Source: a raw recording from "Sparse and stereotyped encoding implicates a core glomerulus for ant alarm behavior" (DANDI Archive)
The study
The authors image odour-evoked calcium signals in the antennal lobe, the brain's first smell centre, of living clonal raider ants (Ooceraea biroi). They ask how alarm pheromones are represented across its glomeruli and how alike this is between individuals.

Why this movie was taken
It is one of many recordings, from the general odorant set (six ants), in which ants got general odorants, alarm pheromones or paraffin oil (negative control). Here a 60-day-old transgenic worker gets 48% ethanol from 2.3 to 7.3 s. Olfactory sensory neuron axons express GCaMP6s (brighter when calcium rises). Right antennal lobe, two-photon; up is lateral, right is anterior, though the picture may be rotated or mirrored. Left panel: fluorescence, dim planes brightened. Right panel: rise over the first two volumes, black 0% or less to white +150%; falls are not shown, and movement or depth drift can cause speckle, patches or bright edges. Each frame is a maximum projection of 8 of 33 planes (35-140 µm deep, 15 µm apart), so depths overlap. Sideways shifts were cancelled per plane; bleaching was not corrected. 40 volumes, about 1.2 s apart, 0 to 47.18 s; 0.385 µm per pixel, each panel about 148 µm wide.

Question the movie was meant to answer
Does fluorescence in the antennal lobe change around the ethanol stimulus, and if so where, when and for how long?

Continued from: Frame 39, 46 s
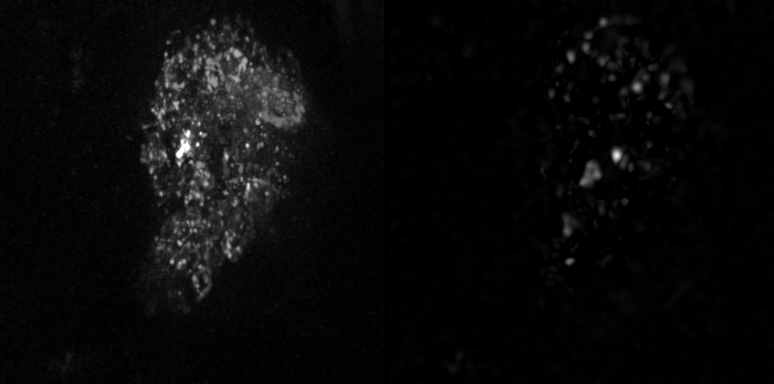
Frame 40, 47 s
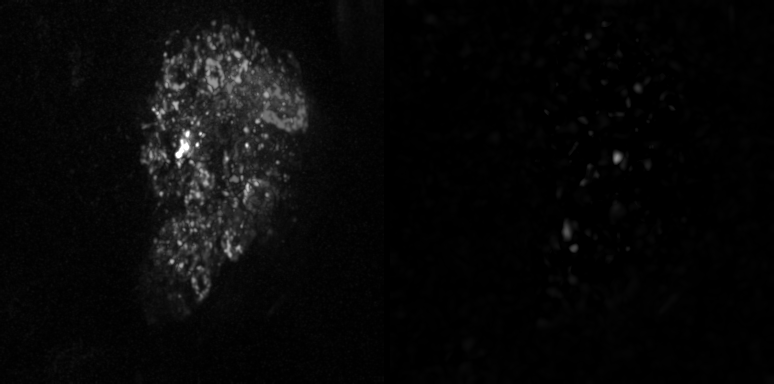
The lobe ends the recording back near its resting depth, its sensory terminals showing little excess calcium about 40 s after ethanol ended. Within one volume, the patch on the ring glomerulus below the brightest cluster collapses to faint fragments of its rim and the broad-end speckle nearly vanishes. The broad-end rings and the cup-shaped glomerulus regain their outlines at the same time, so the 46 s rises were probably displacement.

The compact spot beside the dark core gap loses about 40% of its rise but stays clear. Surviving this shift makes prolonged spontaneous calcium in a few axons more plausible, although a lasting local offset is not excluded. A small elongated rise toward the narrow end also persists, but is smaller than a glomerulus.

Overall, one ethanol response probably stands clear of the movement. The oval marginal patch rose during the puff, was strongest around 6 s and had mostly faded by 12 s. None of the depth shifts since, in either direction, lifted that place above about a quarter of its peak. A weak or brief response elsewhere could still have been hidden by movement.

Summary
Olfactory sensory neurons carry odour signals from the antenna into the lobe, where their terminals form glomeruli. In insects generally, axons carrying the same receptor converge on one glomerulus. GCaMP6s here reports calcium in these incoming axons, not the lobe's output.

At 0 s the terminals were at rest, and several glomeruli showed bright rims around darker cores. During ethanol (2.3-7.3 s), scattered rises appeared and changed place between volumes. One oval, glomerulus-sized patch at the margin near the brightest cluster held its position. It appeared at 5 s, averaged about a 37% rise at 6 s, and fell smoothly to about 15% at 10 s and a faint ring by 12 s.

Afterwards the lobe probably shifted repeatedly in depth. Strong rises at 21, 24, 36 and 39 s came as glomerular outlines were lost, and vanished within one volume as the outlines returned. A small rise beside the dark core gap showed weakly at 31-35 s and strongly from 41 s to the end. By 47 s the lobe was otherwise near rest.

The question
Yes, probably, in one small place. The oval marginal patch rose about 2.5 s after the ethanol command, was strongest around 6 s and had mostly faded by 12 s, about 5 s after offset. Depth shifts are a poor explanation: none at any other time lifted that place above about a quarter of its peak. In another ethanol recording of the same ant a patch at the matching margin rose in the same volume, and a second ant given ethanol showed one at a similar place, slightly later. This ant's recording with 3-hexanone showed none at the matching place. Matching glomeruli between recordings is by position only.

Most other changes cannot be assigned to ethanol. The glomerulus-sized pair at 2 s is poor evidence, because similar pairs returned in clean air at 21, 24, 36 and 39 s and cleared too abruptly for GCaMP6s (22, 25, 38, 40 s). The core haze recurred without odour. Fluorescence averaged over the lobe rose only about 2-3% during the puff, and faint light outside the lobe rose by a similar fraction, so a diffuse response is not shown. The other ethanol recording of this ant also showed a much stronger rise in a round glomerulus on the side opposite the oval patch; no such rise appeared here, and movement or a different imaged depth may have hidden it.

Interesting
1. The lobe seems to move between recurring depths at irregular intervals (21-22, 24-25, 36-40 s). Muscle contraction or haemolymph pumping might drive this. I am fairly confident of movement, but not of its cause. Faster volumes with a calcium-insensitive marker, alongside video of the body and heart, would test it.

2. A compact rise beside the dark core gap, about 5 by 4 µm and so smaller than a glomerulus, came up weakly at 31-35 s and strongly from 41 to 47 s, through apparent shifts. It could be prolonged spontaneous calcium in a few axons, perhaps under local control; confidence is low, since a lasting local offset could mimic it. Long odour-free recordings with a reference marker, before and after silencing the antennal nerve, would help.

3. Glomeruli differ in resting appearance: some are rings, and one cluster is persistently very bright. Rings suggest axons ending mainly at the rim (moderately sure); in hornets, sensory axons enter each glomerulus through its outer rim (PMC5469875). The bright cluster could have denser axons, more GCaMP or higher resting calcium (undetermined). Axon and synapse staining plus a ratiometric calcium reporter could separate these.

